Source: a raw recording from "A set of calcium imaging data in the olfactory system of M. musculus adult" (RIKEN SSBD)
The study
In vivo two-photon GCaMP imaging of sensory neurons, their axon terminals in olfactory bulb glomeruli, and mitral/tufted cells. The collection compares activity during nasal airflow and during odors at several dilutions.

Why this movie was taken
It is one of several repeated trials on field posterior1 at airflow rates 100, 200 and 300; this is rate 200 (probably mL/min), trial 3. It shows olfactory sensory neuron axon terminals in glomeruli of a living mouse; the GCaMP variant is not recorded. Both panels show the same 509 x 509 µm field, 1.99 µm per pixel. Left: fluorescence in gray, fixed contrast, lightly smoothed. Right: dF/F against the mean of 0-9 s, blurred by 4 µm: black no change, red +12%, yellow +32%, white +60% or more, blue -10%, cyan -20%. There are 104 frames, 0.429 s apart (3-frame running mean), from 0.0 to 44.2 s. Stimulus times are not recorded; onset near 13 s is only inferred from other trials in the series, and the end is unknown. No motion or bleaching correction was made, and detector offset was not subtracted. The scan is too slow to resolve sniffs; fast flicker or banding may be aliasing. The recording was not chosen for its content and may be uneventful.

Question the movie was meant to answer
Does the calcium signal in these axon terminals change during nasal airflow without an odor named, and if so, when and in which glomeruli?

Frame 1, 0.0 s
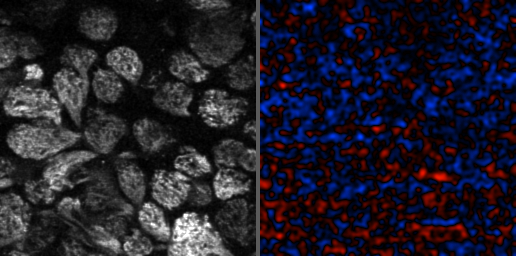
Olfactory sensory neurons from the nasal epithelium end here as glomeruli, the rounded, GCaMP-filled territories packed across the field. In mice, each glomerulus generally collects axons from neurons expressing one odorant receptor, so neighbours can be tuned differently. Some glomeruli taper into fibre strands, and streaked bundles run between those in the lower left, probably incoming axons of the nerve layer. The dark gaps probably hold unlabelled juxtaglomerular cells, glia and vessels.

When these neurons fire, calcium enters their terminals and triggers glutamate release onto mitral, tufted and periglomerular cells; GCaMP reports that presynaptic calcium, which local inhibition can also reduce. Other work shows that many sensory neurons respond to air pressure as well as odorants, through cAMP signalling. The trial asks whether airflow alone engages these terminals, and whether it does so in all glomeruli or a subset.

For now the terminals appear to be at rest: dF/F is a fine mixture of small rises and dips that mostly ignores glomerular borders. The few stronger horizontal streaks cut along scan lines, so they could be slight movement or aliased sniff-linked activity and do not establish a response. Brightness differences between glomeruli probably reflect GCaMP level, axon density and depth as much as resting calcium.

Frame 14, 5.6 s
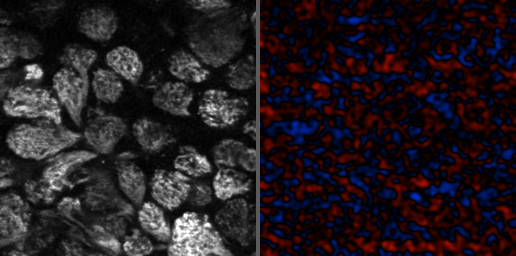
The sensory terminals remain at baseline: no glomerulus raises or lowers its GCaMP signal as a unit, so no receptor-defined group of axons is showing a sustained change in presynaptic calcium. The glomeruli and fibre strands keep their shape and place, which argues against any large brain movement.

The upper half of the field does drift, from mostly slight dips in the first 2 s to slight rises from about 4 s. The drift is only about 2% and crosses glomerular borders, but it lies in the labelled tissue and hardly touches the dark gaps, so added background light is an unlikely cause. A small shared rise in breathing-driven input is possible, as is slow movement in depth or a change in laser power. All these frames also fall within the 0-9 s reference, so early dips and later rises are partly two sides of one drift.

The horizontal bands appear at different heights from moment to moment, supporting the earlier caution: brief field-wide fluctuations, perhaps breathing-linked, could be caught partway through a scan.

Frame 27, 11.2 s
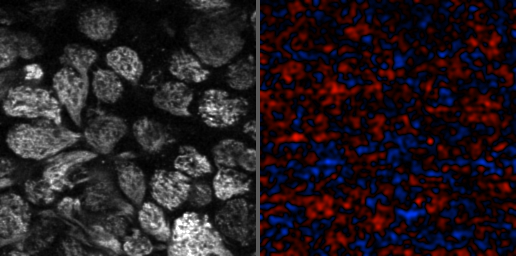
The sensory terminals are still at rest: no glomerulus holds a change in GCaMP signal, so no receptor-defined axon group is visibly receiving steady excitation yet. The last frames fall after the 0-9 s reference, so the lack of a response there is a fairer test than before, and it fits the inferred onset near 13 s.

A few weak changes of 2-3% briefly follow glomerular territory. A bright glomerulus at the right rises slightly at 6.4 s, the large tapered one at the left at 7.3 s, and the very bright one at the lower edge dips around 8.6-9.4 s. Each fades within about a second, as expected if breathing-linked input were sampled unevenly, though noise or slight depth movement could do the same.

The upper-half rise suggested earlier does not build: that region eases back to its reference level by about 10 s, then lifts again by about 1% at 11.2 s. This favours fluctuation over a steady build-up of presynaptic calcium.

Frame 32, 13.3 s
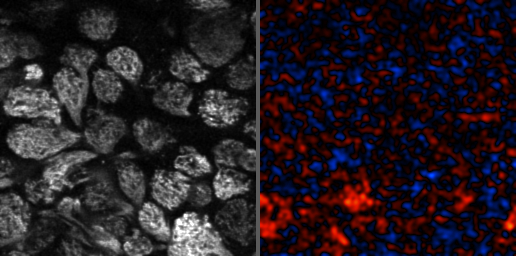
Sensory axons in a few glomeruli have probably begun to fire: at 13.3 s GCaMP rises in patches that fit glomeruli, the first sign of calcium entering terminals as receptor-defined groups. Until 12.9 s there was only the familiar flicker. The clearest rises, roughly 5-10% averaged over each glomerulus, are in the dim glomerulus beside the streaked fibres, the right-edge one, the small dim one at the lower right and the large one at the lower left edge. A patch in the fibre region below also lifts. The very bright lower-edge glomerulus does not join them, so a uniform brightening is unlikely.

The timing fits the inferred airflow onset, and pressure-sensitive or odor-trace-driven input could both explain it. All the rises lie in the lower third: if lines are scanned downward, input may have arrived partway through a frame, so the upper glomeruli cannot yet be called unresponsive. The running mean also blurs onset and dilutes early amplitude. One frame does not establish a sustained response.

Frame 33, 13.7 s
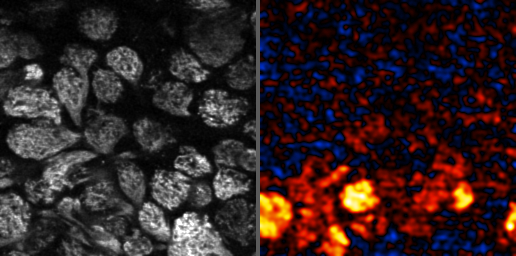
Sensory axons in a subset of glomeruli are now clearly firing together, and their presynaptic calcium is climbing fast. GCaMP goes from under 10% to about 35% above baseline within one frame interval in the dim glomerulus beside the streaked fibres, and rises by roughly 25-30% in the lower-left one, the small dim lower-right one and the right-edge one. Each signal fills its glomerulus and stops near the border, as expected when axons sharing a receptor are recruited together. A patch in the lower fibre region also rises, perhaps from calcium in incoming axons or from terminals among them.

Weaker rises reach the neighbour left of the small lower-right glomerulus and a central glomerulus. The very bright lower-edge glomerulus stays near baseline despite lying among responders, so neither a uniform brightening nor scan position explains the pattern. Most upper glomeruli remain quiet, but they may still lag by part of a frame. Differing sensitivity to pressure or to trace odors in the airstream could each produce this selectivity.

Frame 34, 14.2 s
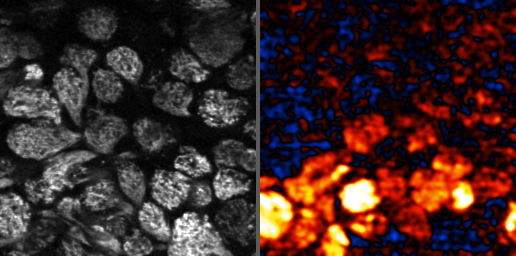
The axon response is strengthening and widening: the first glomeruli keep gaining presynaptic calcium while further receptor-defined groups join at lower amplitude. GCaMP in the dim glomerulus beside the streaked fibres and in the small lower-right one now reaches or nears 60% above baseline, the top of the display range. The lower-left glomerulus and the right-edge one follow at about 45%.

The larger neighbour of the small lower-right glomerulus rises to nearly 20%. The central glomerulus, the one to its right and the tapered one below them show rises of about 10% filling much of their outlines. The streaked bundles brighten lengthwise, suggesting calcium entry along active axons too. Graded receptor sensitivity could explain this spread, but the running mean stretches an abrupt onset over about three frames, so later appearance need not mean later firing.

The very bright lower-edge glomerulus still does not rise. Most upper glomeruli remain quiet after another scan, making a partial-frame lag less likely.

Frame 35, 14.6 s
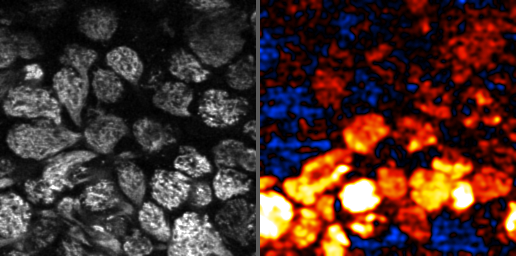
The weaker-responding axon groups are now catching up, so airflow is probably engaging a broad, graded set of glomeruli in the lower half of the field. The larger neighbour of the small lower-right glomerulus gains presynaptic calcium from nearly 20% to almost 30%. The central glomerulus and the tapered one below it reach about 20%, and the streaked bundles brighten further along their length. The glomerulus at the right, beside the small lower-right one, now rises as a unit by about 15%. The strongest responders are at the top of the dF/F range, but their fluorescence itself still grows by about 15-20% in this one step, so they have not yet reached a plateau.

Continued firing and accumulating calcium probably drive the climb, although slow GCaMP kinetics and the running mean also delay it.

The very bright lower-edge glomerulus and two large left-hand glomeruli dip slightly. Presynaptic inhibition is possible, but the dips are near the baseline flicker. The large dim upper-right glomerulus and an upper-left tapered one show only faint rises, still uncertain.

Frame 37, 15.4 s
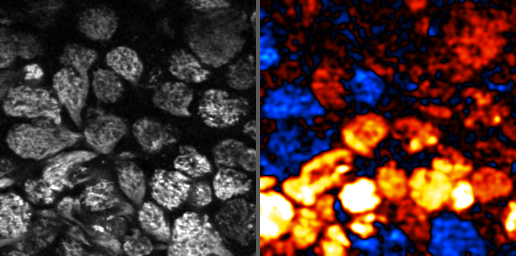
Presynaptic calcium is now moving in both directions: the excited axon groups hold or still climb, while others fall below baseline. The dips called near flicker at 14.6 s now look more credible, because they last across successive frames and sharpen to glomerular outlines. The round glomerulus beside the upper-left tapered one, the large one to its left and the very bright lower-edge one all fall roughly 5-10%, and a dim left-edge one slightly more.

Presynaptic inhibition by periglomerular circuits, suppressed sensory firing or airflow clearing a trace odor could each lower calcium. The upper-left tapered glomerulus rises right between two dippers, which argues against a shared background change, though slight depth movement remains possible.

Recruitment also reaches the upper field weakly: the large dim upper-right glomerulus now rises as a unit by about 10%. Lower down, the climb is slowing: the tapered glomerulus below the central one passes 25%, while the strongest responders, though still clipped in dF/F, have levelled off in fluorescence since about 15.0 s.

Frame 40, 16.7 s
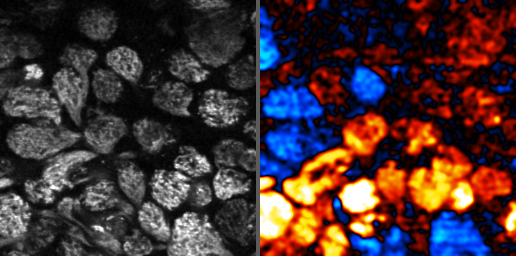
Presynaptic calcium keeps draining from the suppressed axon groups, while the excited ones have mostly stopped climbing and some are slipping back. The round upper-left glomerulus, the large one to its left and the very bright lower-edge one deepen frame by frame to roughly 10% or slightly more below baseline. The left-edge one approaches 20%, and the large tapered left glomerulus, patchy before, now falls by about 10% across much of its body. This steady deepening within outlines makes flicker unlikely as the cause. It also suggests these terminals had ongoing calcium entry before airflow, as sensory axons at rest are known to have (PMC13116878), so either weaker sensory firing or presynaptic inhibition could reveal itself as a slow fall as calcium clears and GCaMP relaxes.

Among the excited groups, the central glomerulus and the tapered one below it ease slightly, and the upper-left tapered and large upper-right glomeruli fade too. The strongest responders are not exempt: although clipped in dF/F, the dim glomerulus beside the streaked fibres has lost about a sixth of its fluorescence rise and the small lower-right one about a quarter, while the right-edge one holds. Receptor adaptation or feedback inhibition could contribute.

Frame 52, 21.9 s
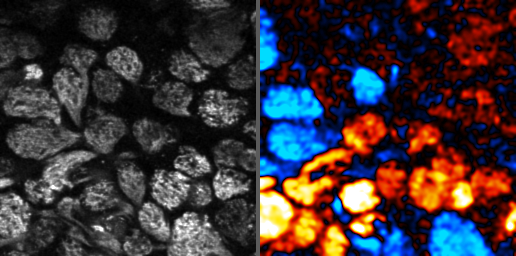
Most of the suppressed axon groups keep losing presynaptic calcium, while the excited ones slowly weaken without switching off. GCaMP in the large left glomerulus, the round upper-left one and the large tapered left one falls together from about 10% to nearly 20% below baseline, close to the lower limit of the colour scale, so the true loss may be larger. The very bright lower-edge one reaches a similar level but has been nearly flat since about 20 s, as a single early drop followed by calcium clearance would predict. The groups still sinking fit that less well; there the sensory drive probably keeps falling, or inhibition keeps building. Uniform bleaching is unlikely, since many upper glomeruli stay near baseline.

Among the excited groups, the central glomerulus, the tapered one below it and the large lower-right one ease by several percent, and the upper-left tapered one fades almost to baseline. The strongest responders sag as well: the dim glomerulus beside the streaked fibres and the small lower-right one keep only about two-thirds of their peak fluorescence rise, the lower-left one more. Gradual receptor adaptation or presynaptic inhibition fits, and the large part that persists suggests airflow is still driving them.

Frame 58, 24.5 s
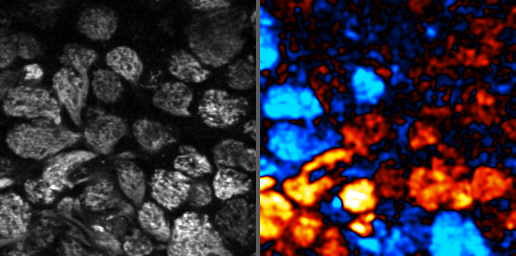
All the strongest axon groups are now losing presynaptic calcium fast, so the slow sag has turned into a steep fall. The lower-left glomerulus drops to roughly 25-30% above baseline, the small lower-right one to about 25%, and the right-edge one falls furthest, from about 40% to 10% in just over a second. The dim glomerulus beside the streaked fibres leaves the top of the range last, at 24.5 s. Decline is slow until about 23.2 s, then quickens: the tapered glomerulus below the central one halves from about 13% to 6% over the last three frames.

This near-simultaneous drop could mean that airflow has just stopped, about 10 s after the response began, with calcium clearing as firing falls. Adaptation or feedback inhibition remains possible, since the glomerulus to the right of the small lower-right one holds or rises slightly and the streaked bundles have only begun to fade.

The suppressed groups show no rebound, and the very bright lower-edge one stays just under 20% below baseline. If airflow has ended, their inhibition or lost drive outlasts it, at least briefly.

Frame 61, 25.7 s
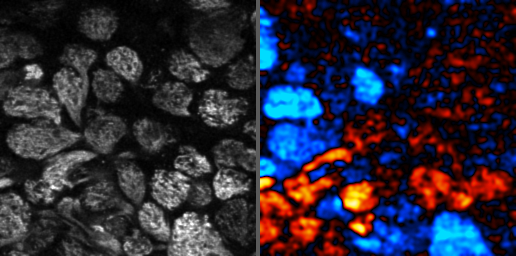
The excited sensory axons keep losing presynaptic calcium together, which strengthens the case that airflow has ended or its drive has dropped sharply. GCaMP in the dim glomerulus beside the streaked fibres roughly halves to about 25% above baseline in just over a second, and the lower-left one falls to a third, under 10%. The glomerulus to the right of the small lower-right one, the earlier exception, now weakens too, while the central glomerulus and its right-hand neighbour fade toward baseline.

The speed is plausible for calcium clearance plus GCaMP unbinding, smoothed by the running mean. The streaked bundles have now joined the fall, losing about a third of their rise since 23 s, which ties at least part of their signal to calcium in active axons. They and the small lower-right glomerulus fall less steeply than the lower-left one, so residual firing or slower calcium handling may differ between axon groups.

The suppressed groups stay near 15-20% below baseline with at most a slight easing, and the small bright glomerulus at the upper left slips below it. Lingering inhibition or reduced sensory firing could explain this, as could slow drift; a simple mirror image of excitation would not.

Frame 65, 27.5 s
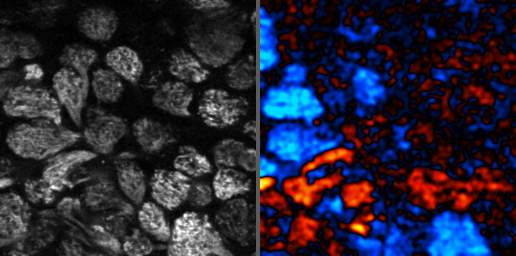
Presynaptic calcium is returning toward rest in most excited axon groups, and recovery now shows in several suppressed ones, as expected if the airflow drive has ended. GCaMP in the dim glomerulus beside the streaked fibres falls steadily from about 25% to just over 10% above baseline, while the lower-left one becomes patchy and reaches baseline. The small lower-right glomerulus and its neighbours ease more slowly.

The very bright lower-edge glomerulus and the round upper-left one climb back from nearly 20% to about 10-15% below baseline, probably because ongoing sensory input returns or presynaptic inhibition lifts. The large tapered one wavers near 12-14%, having eased slightly since 24 s, and the large left glomerulus stays near its lowest level, so one shared inhibitory signal is unlikely to explain every group.

The streaked bundles, after losing nearly half of their rise along with the terminals, now level off. The part that fell is well explained by calcium entry, as I suggested. The part that remains does not follow the terminals; lingering axonal calcium or a slight depth change could hold it up, but the field has moved sideways by less than half a micrometre, too little to suggest a lateral shift.

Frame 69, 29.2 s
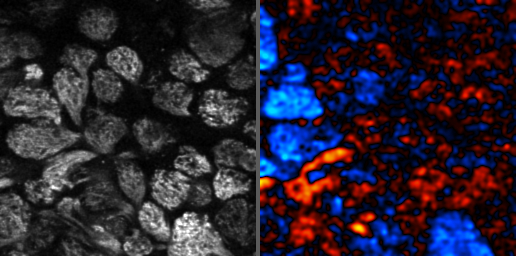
Presynaptic calcium is converging on its resting level from both sides, as expected if the airflow drive has ended and the sensory axons are returning to ongoing activity. GCaMP in the dim glomerulus beside the streaked fibres falls from just over 10% above baseline to a patchy few percent, so the strongest responder has nearly cleared. The large lower-right glomerulus and its neighbours ease only slightly and break into patches.

Recovery now includes the suppressed groups that lagged: the large left glomerulus and the large tapered one climb by several percent, while the round upper-left and very bright lower-edge ones continue upward to roughly 10% or less below baseline. Sensory input or release from presynaptic inhibition probably returns at a different pace in each group.

The streaked bundles stay near 15-20% above baseline while the terminals clear. Their earlier fall with the terminals still supports calcium in active axons, but this flat remainder does not look like decaying calcium; a slight depth change is a likelier cause, and sustained activity in some axons cannot be excluded.

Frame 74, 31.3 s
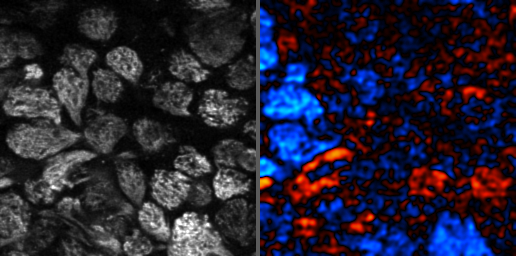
The sensory axons are settling near rest at different rates, and the excited groups no longer fade together. The dim glomerulus beside the streaked fibres, one of the strongest responders, has lost its last patchy elevation, and the small dim lower-right one is also near baseline. The lower-left one now leans a few percent below, so its terminals may briefly undershoot, though drift could do this.

By contrast, the bright glomerulus at the right stops fading and holds at roughly 5-7% above baseline within its outline, while the large lower-right one stays patchy at about 4%. Weak breathing-driven firing or relief from presynaptic inhibition could sustain their calcium; a small depth shift is an alternative.

Recovery of the suppressed groups has slowed: the large left glomerulus, the very bright lower-edge one and the large tapered one all stay close to 10% or slightly more below baseline. My 29.2 s picture of both sides converging was therefore too uniform. The streaked bundles hold their plateau while the dips between and beside them weaken, so a single lasting shift does not explain both; the dips may instead share the recovery of the suppressed terminals.

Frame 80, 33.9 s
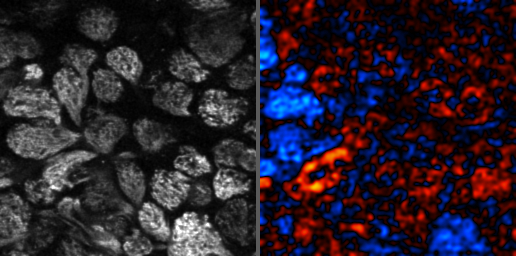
The suppressed sensory axons are regaining presynaptic calcium very slowly, about 20 s after airflow probably began and well after most of the excitation has cleared. The large left glomerulus eases by only a few percent, to just over 10% below baseline, and the very bright lower-edge one recovers slightly. The large tapered one barely changes overall. This is too slow for calcium clearance or GCaMP kinetics alone, so reduced ongoing sensory drive or lingering presynaptic inhibition probably persists. Slow drift may contribute, but uniform bleaching should also have dimmed the unresponsive upper glomeruli, which stay within a few percent of baseline.

The large lower-right glomerulus remains in weak patches while the bright right-hand one holds near 7% above baseline, so their late elevations do not follow one shared course.

The streaked bundles do not decay; their lower strand brightens locally. Faint partial rises in the central glomerulus and rim-like ones at the upper right fail to fill their territories, so small tissue movement remains likelier there than new receptor-defined recruitment.

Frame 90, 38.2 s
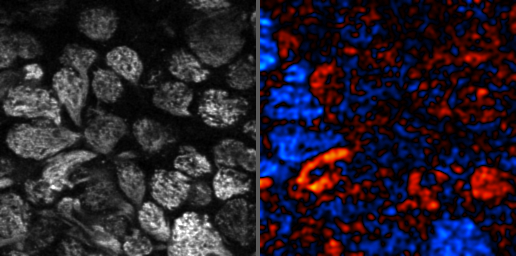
The sensory axons remain in a slow, uneven return to rest, with no new broad recruitment. The large left glomerulus holds about 11% below baseline until about 35 s, then regains presynaptic calcium to about 7% below. The large tapered one and the very bright lower-edge one ease less, while the round upper-left one is now close to baseline. These separate paces fit ongoing sensory drive, or release from presynaptic inhibition, recovering differently in each axon group.

Between the suppressed glomeruli, the upper-left tapered one wavers up to about 5% around 36.5-37.3 s and has slipped to half that by 38.2 s, strongest along one edge. Brief low-level firing is possible, but flicker or a small tissue shift could explain it. The right-hand glomerulus stays 7-9% above baseline and its large lower-right neighbour patchier, with no decay. The streaked bundles persist too, so a slight depth change may hold up some of these late elevations.

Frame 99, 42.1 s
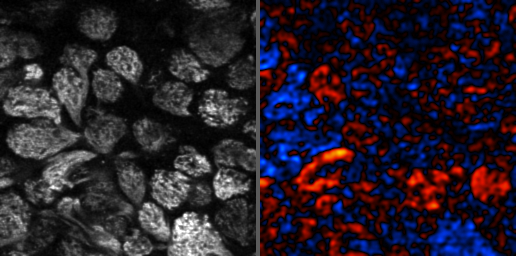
The suppressed sensory axons inch closer to rest, while the weak late elevations neither clear nor grow into a second response. Presynaptic calcium in the large left glomerulus and the large tapered one stays roughly 7-9% below baseline until about 41 s. By 42.1 s both break into weaker patches, closer to 5%, and the very bright lower-edge one eases slightly. Ongoing sensory drive is probably still recovering, or presynaptic inhibition lifting, nearly 30 s after the inferred onset, but the last step comes with a slight field-wide rise, so part of it may be flicker.

The upper-left tapered glomerulus now holds its weak rise of about 5% across most of its upper body rather than along one edge, so low-level firing is a little more plausible than I judged at 38.2 s. The large lower-right glomerulus also fills in somewhat and its right-hand neighbour stays 7-9% up. The streaked bundles still show no decay, so a lasting depth change could contribute to all these elevations.

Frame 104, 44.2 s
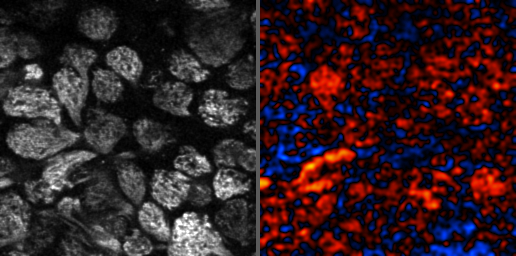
The sensory axons end the trial close to rest, with the last suppression lifting and one weak local elevation firming up. The upper-left tapered glomerulus fills its rounded body evenly, at roughly 8-10% above baseline, by 42.9-43.3 s, while the large left glomerulus beside it is still about 5% suppressed. Renewed low-level firing in that axon group is therefore more plausible than at 42.1 s, although a small depth shift could also brighten one body.

The large left glomerulus, the large tapered one and the very bright lower-edge one break into weak patches by 44.2 s, within about 3% of baseline. Sensory drive may be returning, or presynaptic inhibition lifting, but labelled tissue across the upper field rises by about 3% at the same time while the dark gaps hardly change, so a shared fluctuation probably exaggerates this recovery. The streaked bundles still do not decay.

Overall, a subset of axon groups fired from about 13 s and faded sharply from about 24 s, while others lost calcium and recovered much more slowly.

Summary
Olfactory sensory axons converge by receptor type into glomeruli, and GCaMP here reports the presynaptic calcium that drives their glutamate release. Until 12.9 s no glomerulus held a change. From 13.3 s a subset, mostly in the lower half of the field, gained calcium. By 14.2 s the dim glomerulus beside the streaked fibres and the small lower-right one were near 60% above baseline, the right-edge and lower-left ones near 45%, with others rising in graded fashion. The strongest peaked at about 15-16 s.

From about 14.6 s other axon groups lost calcium, including the round upper-left glomerulus, the large left one and the very bright lower-edge one. They deepened to nearly 20% below baseline by 21.9 s, close to the limit of the scale. Weaker sensory firing or presynaptic inhibition could explain this.

Most excited groups, strong and moderate, sagged from about 15-17 s. A sharper, shared fall began near 24 s, probably because airflow ended, and the strongest responders were near baseline by about 29-31 s. The suppressed groups recovered unevenly, to within a few percent of baseline by 44.2 s. The streaked bundles lost about half of their rise with the terminals, then stayed 15-20% up, which calcium alone explains poorly.

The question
Yes: terminal calcium changes without a named odor, in both directions and only in some glomeruli. The movie answers this clearly for whether and which, but only partly for when and why. Rises begin at 13.3 s and are obvious at 13.7-14.2 s. The dim glomerulus beside the streaked fibres, the lower-left, small lower-right and right-edge ones respond most. The 21.9 s frame shows excited and suppressed glomeruli side by side, and 31.3 s shows suppression outlasting most excitation.

Two repeat trials at rate 200 show the same excited and suppressed groups, rising near 13 s and falling near 24 s; single trials at 100 and 300 keep that timing. This makes a timed airflow from about 13 to 24 s likely. Stimulus times are still unrecorded, the running mean blurs onset, and trace odors or altered breathing could contribute.

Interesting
1. Neighbouring glomeruli change in opposite directions. Airflow may excite some receptor groups while inhibition, or loss of a trace odor, lowers others. I am confident of the opposite signs, which repeat across trials, but not of the cause. Resting glomerular calcium partly depends on sensory firing and nasal airflow (PMC13116878), so there is ongoing drive to lose. Blocking GABA-B and D2 receptors on the terminals, and comparing filtered with unfiltered air, would separate these.

2. Suppression builds with time constants of about 2-5 s and outlasts excitation by more than 10 s in some groups, whereas most excited groups clear with time constants of about 1-3 s. The slow recovery is too slow for calcium clearance alone, so sensory drive may stay reduced or inhibition may linger. Confidence is moderate: unresponsive glomeruli stay within a few percent of baseline, against uniform bleaching, but depth drift remains possible. No-airflow trials, imaging at several depths and recorded breathing would test it.

3. Strong and moderate responders sag alike during airflow, most keeping about 60-80% of their peak rise at 19-23 s, while a few in the fibre region hardly sag. At rate 100 the dim glomerulus keeps only about a quarter of a smaller peak, and at 300 almost nine-tenths. Receptor adaptation or feedback inhibition may therefore win more easily when drive is weak. Confidence is moderate for the sag and low for rate dependence, from one trial each at 100 and 300. Repeated trials at each rate and varied airflow durations, with Cnga2 loss to test dependence on cAMP signalling, would help.

